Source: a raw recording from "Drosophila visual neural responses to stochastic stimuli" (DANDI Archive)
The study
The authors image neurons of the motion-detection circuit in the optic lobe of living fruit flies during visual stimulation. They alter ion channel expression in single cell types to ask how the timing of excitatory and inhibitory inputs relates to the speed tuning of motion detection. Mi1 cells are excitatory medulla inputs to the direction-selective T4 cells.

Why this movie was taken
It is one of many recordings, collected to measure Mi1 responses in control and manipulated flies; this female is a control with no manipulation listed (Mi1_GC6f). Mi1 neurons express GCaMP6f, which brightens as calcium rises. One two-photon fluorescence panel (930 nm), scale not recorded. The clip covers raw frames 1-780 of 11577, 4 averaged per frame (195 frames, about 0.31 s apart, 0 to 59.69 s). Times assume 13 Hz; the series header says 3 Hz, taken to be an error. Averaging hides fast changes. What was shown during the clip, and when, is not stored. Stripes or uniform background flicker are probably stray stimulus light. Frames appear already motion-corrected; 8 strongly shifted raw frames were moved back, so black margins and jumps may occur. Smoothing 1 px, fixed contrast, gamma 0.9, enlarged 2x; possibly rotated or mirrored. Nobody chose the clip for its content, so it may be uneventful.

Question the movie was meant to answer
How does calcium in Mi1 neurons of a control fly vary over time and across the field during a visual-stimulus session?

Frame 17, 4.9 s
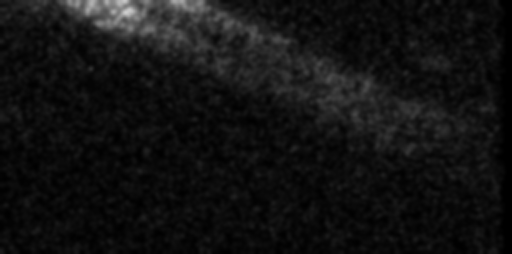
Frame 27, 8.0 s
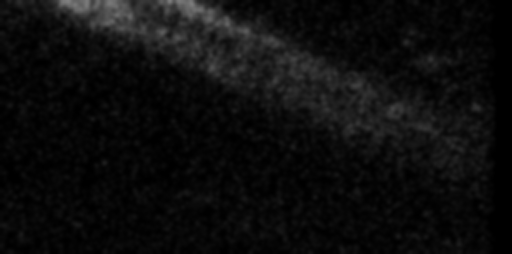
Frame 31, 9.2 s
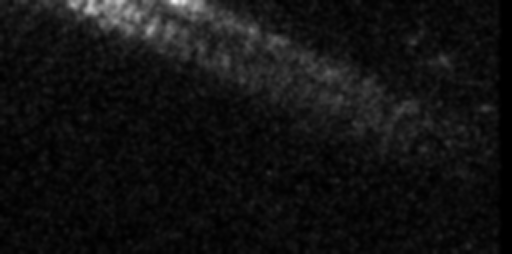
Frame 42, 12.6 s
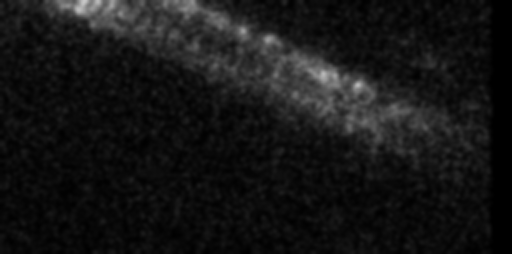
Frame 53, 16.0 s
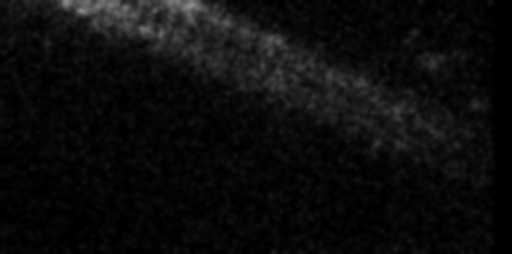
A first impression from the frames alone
Mi1, an ON cell, shows a calcium rise at light-off that varies in size between cycles. Seen: after the background drops (about 6.1, 10.2, 14.1, 18.1, 26.1 and 30.1 s) the columns beside the top end brighten by roughly a third to a doubling over one or two frames and fade over about a second. The rise is barely present after the fifth flash (22.5 s) and largest after the seventh (30.5-30.8 s). Loss of stray light would lower the signal, so it cannot produce the rise. Known: published Mi1 flash responses return to baseline at light-off (PMC13211874). Inference: these columns may be released from surround or feedback inhibition, or rebound after suppression. Pooling in a layer with unequal receptive-field illumination is an alternative.

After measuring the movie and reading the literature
Fly ON cells beside lit zone brighten at light-off
In one control fly, Mi1 neurons at one border of the strongly light-driven part of the eye map barely responded when a light came on but brightened by about 35% for about a second when it went off; the cause is untested.

Mi1 neurons carry light-increment signals to the T4 motion detectors. The tests that would settle the cause here (a known stimulus, receptive-field maps, discs of growing size, blocked inhibition) could not be run, and replication failed for want of material: none of five other clips contains a flash train. Everything below comes from one fly and seven flashes.

Along the layer the response divides by position. Columns in the middle rise fourfold at light-on in 7 of 7 flashes and do nothing consistent at light-off (4 of 7 up, mean 1.02). Towards the top end the ON response collapses within about 80 pixels. Just there calcium rises when the light goes off: six of seven events up by 21-62%, one flat, mean 35%, p=0.004. Four of the seven exceed every unstimulated step. The signal stands above its pre-light level in 7 of 7, five of them clearly; omitting the first cycle, which began dim, the overshoot is 39%. The location holds when chosen on half the cycles and tested on the rest.

The rise has the wrong sign for stray light and survives three coordinate frames. Averaging four raw frames blurs its timing but cannot make a one-second event. A focal z-movement is not excluded.

Two parts of the first report fail or need changing. The difference in size between cycles is within ordinary fluctuation (p=0.19-0.29). The far end also changes: it dips during light in 7 of 7 and recovers at light-off in 7 of 7, without a reliable overshoot (5 of 7, p=0.40).

Inhibition from lit neighbours, released at light-off, remains the leading account, at about 45%. The dip at the far end fits it. The top flank does not fit the simple form: it shows no dip before the rise (end of light 1.12 times pre-light, above 1 in 5 of 7). Rebound after weak scattered light, or a display that brightens elsewhere as the main patch dims, are both live. No inhibitory cell or receptor is identified.

The kind of effect is known. A few Tm9 cells with reversed flash polarity were put down to receptive fields beyond the screen (PMC8371135), and a Mi1 flash study kept only positively correlated regions (PMC6845231). Another found that Mi1 returns to baseline at light-off (PMC13211874). The source paper could not be opened; its abstract is silent. What remains new is a spatial view of an OFF rise in Mi1, in one animal, with an unknown stimulus.

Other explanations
1) Rebound from adaptation to weak scattered light, inherited from lamina or photoreceptors, about 23%. FOR: topmost columns combine a slow ON rise of +17-22% with an OFF rise; no dip at the top flank. AGAINST: no overshoot in brightly driven columns.
2) Stimulus geometry, about 22%: another part of the display may brighten when the main patch dims, giving an ordinary ON response. FOR: sharp onset, first frame in 6/7; stimulus not stored. AGAINST: stray light returns to its pre-stimulus 12 units at each OFF.
3) A contaminating OFF or ON-OFF cell, about 5%: depth profiles broadly similar, but anatomy and genotype not testable.
4) Motion or focus, about 5%: lateral motion excluded as main cause; a z-movement confined to one end is not excluded. The bright spot rose 18-21% in cycles 4 and 5, where the ROI rose least. Stray light has the wrong sign.

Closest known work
PMC8371135 (opened), nearest: Tm9 calcium to full-field flashes; caption of Fig. 7f says a few cells show a decrease to OFF, 'likely because their receptive fields are positioned outside the boundaries of the screen'. Same: reversed polarity attributed to receptive-field position. Differs: Tm9, an OFF cell, not mapped along the layer. Left as new: the position-resolved OFF rise in Mi1 of one fly.
PMC6845231 (opened): Mi1 calcium to 5 s flashes; only ROIs positively correlated with the stimulus kept, citing Fisher et al. 2015a. Such a filter would drop reversed columns (inference).
PMC13211874 (opened): Mi1 GCaMP6f flashes; transient, plateau, return to baseline at light-off; fast ON and slow OFF subfield. Manually chosen terminals; no OFF rise described.
PMC8891015 (opened): Mi1 voltage receptive fields; only cells more than 22 degrees from the screen bezel used, to cover the surround.
PMC12672718 (opened): model of Mi1 step responses; reviews L1/L2 rebound after light-off.

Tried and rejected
Stray light (wrong sign). Lateral motion (three coordinate frames, ROI slide). Unequal cycles (p=0.19-0.29). 'Only the top end': the far end also rises, but as recovery. Replication in five movies: no flashes. Phase scan, top flank: 1.35 at OFF, 1.27 one frame later (overlapping window), 0.70-1.10 at other non-ON phases; the slow ON rise reaches 1.36 at the ON phase, so this region is ON-OFF rather than OFF-only. My earlier statement of a symmetric double-flank overshoot is withdrawn.
Excerpting and averaging: four raw frames (0.31 s) are averaged, which blurs latency and mixes the transition but cannot create a one-second rise; smoothing blends columns locally. Single-plane imaging pools neighbouring cells, so mixtures of ON and OFF responders are possible. The excerpt includes recording start, hence the cycle-1 exclusion.

